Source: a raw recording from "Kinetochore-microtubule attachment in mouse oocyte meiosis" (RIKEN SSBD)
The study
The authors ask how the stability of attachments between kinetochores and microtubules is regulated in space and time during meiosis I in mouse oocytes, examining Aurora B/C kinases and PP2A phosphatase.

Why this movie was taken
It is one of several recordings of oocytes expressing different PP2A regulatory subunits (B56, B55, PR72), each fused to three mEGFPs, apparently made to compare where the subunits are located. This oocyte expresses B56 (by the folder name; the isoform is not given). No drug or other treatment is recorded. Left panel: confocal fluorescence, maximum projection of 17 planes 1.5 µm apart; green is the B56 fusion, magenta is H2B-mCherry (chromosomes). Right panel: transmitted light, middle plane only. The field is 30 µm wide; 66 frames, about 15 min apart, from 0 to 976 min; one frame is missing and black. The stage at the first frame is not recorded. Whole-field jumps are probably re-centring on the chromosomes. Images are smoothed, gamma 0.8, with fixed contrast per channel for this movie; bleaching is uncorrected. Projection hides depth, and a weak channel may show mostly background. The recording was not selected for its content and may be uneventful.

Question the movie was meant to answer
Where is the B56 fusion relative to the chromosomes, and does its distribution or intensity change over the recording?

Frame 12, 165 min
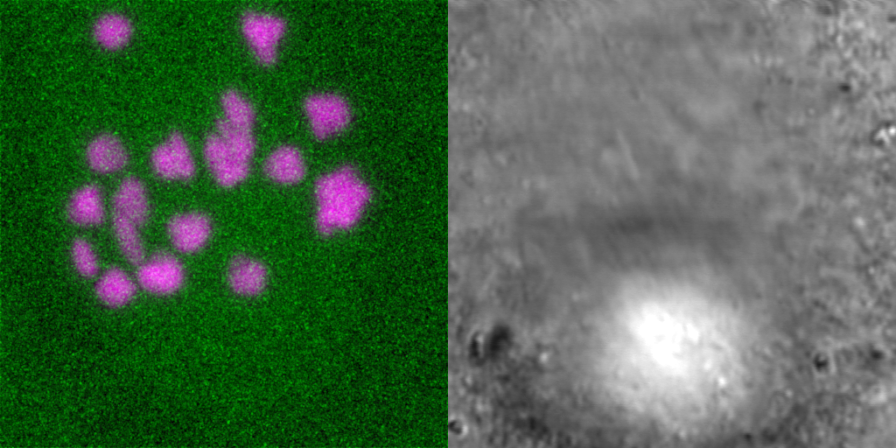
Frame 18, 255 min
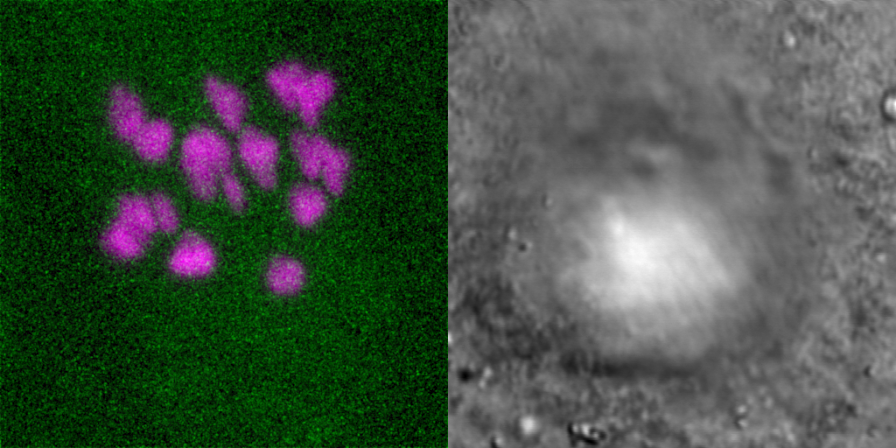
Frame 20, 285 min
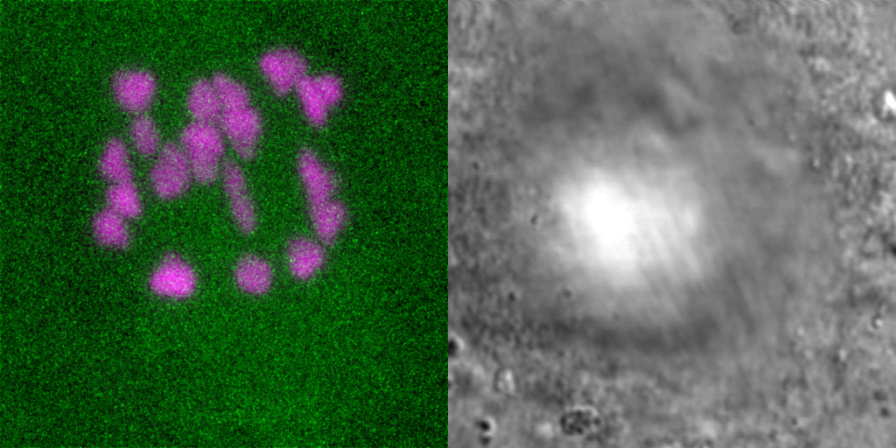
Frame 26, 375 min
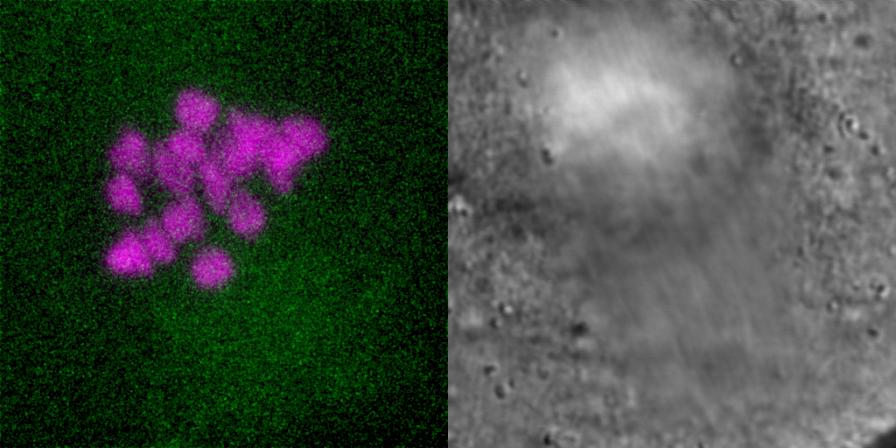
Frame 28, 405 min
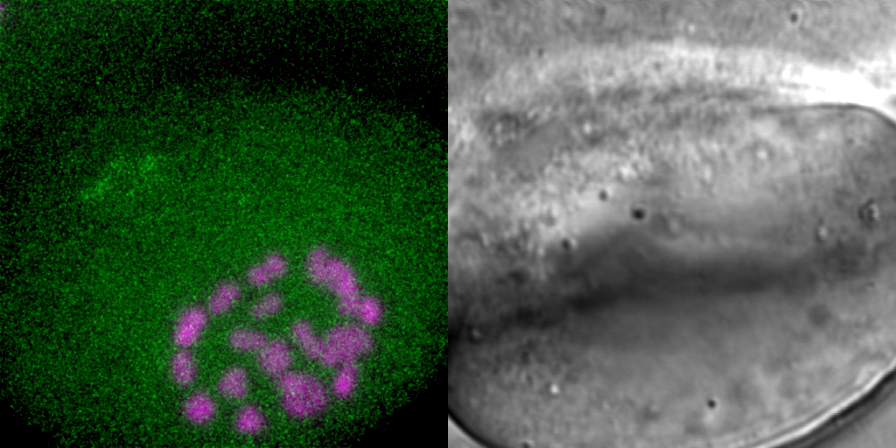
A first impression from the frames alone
Bivalents move steadily past a fixed-looking inclusion, a possible readout of spindle migration toward the cortex. Seen: from about 15 to 195 min the inclusion stays roughly 12 µm from the centre of the bivalents, on one side. From about 210-240 min it draws level, overlaps them near 300-330 min, and is about 5 µm beyond them on the opposite side at 375 min. By my rough contact-sheet reading, that is about 17 µm of relative movement in three hours at a nearly even pace. It starts as the B56 zone and bivalents gain an axis, and the cortex enters the field at 375-390 min on the side the bivalents were heading for. Re-centring cannot create a relative shift. Established: mouse meiosis I spindles migrate to the cortex along their long axis. Inference: the inclusion, probably injection oil, acts as a marker for that migration, which the notes left unexplained and the re-centred field hides. If so, migration begins with bipolarity and before congression is finished. The inclusion is at another depth and could itself be drifting.

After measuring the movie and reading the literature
Chromosomes slide past a cytoplasmic droplet before division
In one mouse egg the chromosomes and a large light-bending droplet slid about 18 micrometres past one another before division, most simply because the spindle moved towards the egg's edge, but the droplet was never shown to stand still.

After nuclear envelope breakdown a mouse oocyte builds its meiosis I spindle near the cell centre and later moves it to the cortex. Re-centring on the chromosomes hides that journey. The first reader proposed a bright inclusion as the landmark.

The needed test comes first: nothing here fixes the inclusion to the oocyte. Stage coordinates are missing, and granules cannot be matched between 15-min frames in meiosis I, though the same method works in meiosis II. Cause and mechanism are untested.

What is seen, in 1 oocyte: the offset holds at 11-15 µm from 15 to 195 min, then bivalents and inclusion pass each other by 18.3 µm by 375 min. The fit gives 0.10 µm/min from about 190 min, with baseline scatter of about 1 µm and uneven steps. Projection and re-centring cannot produce a lateral difference of this size; they do hide depth.

What is inferred: the spindle did most of the moving (about 70%). The direction, 76°, lies within the bivalent orientation, 67-80°, though that orientation is weakly coherent and transmitted-light streaks differ by 11-38°. The cortex comes at least 3.8 µm nearer between 330 and 375 min; before that there are only lower bounds. Onset about 3 h and anaphase about 6.4 h after breakdown follow the published order but come earlier than the published 4 h and 7-9 h.

The inclusion is an unsafe ruler. Injected oil droplets centre actively in meiosis I, 11 of 12, while the spindle goes outwards. Their mean speed, 0.024 µm/min, would supply about 4 of the 18 µm, but single droplets may be faster.

Other movies do not settle it. A clean axial pass was found in 0 of 5. L13 shows an oblique pass of 17-18 µm while its bivalent axis turns; how much is 'across' depends on the axis chosen, and equal parts result for frames 13-19 with the axis of that period. B55 L4 shows an edge-clipped axial shift of about 8.5 µm between frames 20 and 33 in the sense migration predicts, with the cortex appearing ahead. L20 shows no shift to frame 21, L23 was not tracked and B55 L1 is not testable.

Onset before a compact plate is compatible with the data, but the break could be the droplet starting to move and tilt affects the plate measure.

The source abstract says nothing of this and its full text was not found. Spindle migration with a droplet moving the other way is published with better controls. A sound observation, an ordinary likely cause, and nothing clearly new.

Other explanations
1. Inclusion motion supplies half or more: about 25%. For: 11 of 12 oil droplets centred in meiosis I while spindles went outward (PMC7054987). In L13 the net relative shift is 17-18 µm at roughly 10° or less from horizontal, while the bivalent axis is 48-67° in frames 13-19 and turns to about 90°; over frames 13-19 the mean is 0.16 µm/min. My 'across' value of 17.9 µm uses a 75° axis; with the 56° mean axis of frames 13-19 the along and across parts of that segment are about equal (10 µm each, hand-calculated). So the pass is oblique, and turning of the spindle could contribute. Against: published mean speed is about 4 times too slow, and in the main movie the direction follows the bivalents.
2. Cytoplasmic streaming or pushing by the spindle moves the droplet: untested; it overlaps with 1.
3. Segmentation, focus or refraction artefact: under 5%. Lateral re-centring cancels; size and blur are steady.
The identity of the inclusion (oil, lipid, vacuole) is not shown.

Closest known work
PMC7054987 (opened), the nearest: oil droplets injected into mouse oocytes are centred by an actin-dependent process in meiosis I (11 of 12) while the spindle goes outward. Same: a large droplet and chromosomes move in opposite directions. Differs: they tracked in the oocyte frame with a cytochalasin D control; here only a relative track exists. It contradicts using a droplet as a fixed marker.
PMC6168559 (opened at passages): bipolar spindle 3-4 h, migration 4-7 h, anaphase 7-9 h after GVBD. Same order; ours is earlier.
PMC7341875 (opened): bipolar spindles at 2.5-5 h, fairly constant pre-anaphase speed, 8-fold rise after anaphase onset.
PMC6959240 (opened at passages): chromosome centroid used to follow FMN2-driven migration.
PMC8077531 (opened at passages): bipolarization at 3.64 ± 1.17 h in controls, then actin-dependent migration.
PMC3128265 (not opened, abstract): Spire and Formin-2 in spindle positioning.
Left as new: nothing beyond one more unanchored example.

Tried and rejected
Granule block-matching as an independent frame: in the meiosis II control 10-25 tiles per pair agree, but in frames 2-27 no more than 2 agree, so the first reader's refutation test cannot be done.
Cortex distance: lower bounds only before frame 26, apart from the at least 3.8 µm approach between frames 23 and 26; my earlier statement that no approach could be measured was too strong.
Inclusion blur as a depth signal: no clear trend.
Transmitted-light orientation (38-65°): disagrees with the movement; diagonal streaks over the inclusion may contaminate it, but this was not tested.
Automatic inclusion tracking in other movies: unreliable where clipped by the field edge. L13 was re-tracked, and the two trackings differ by up to about 4 µm at the ends. B55 L4 is not constant as I first wrote: its y offset goes from -2.5 µm (frame 20) to -11.0 µm (frame 33), edge-clipped. L13 polar body direction could not be settled.

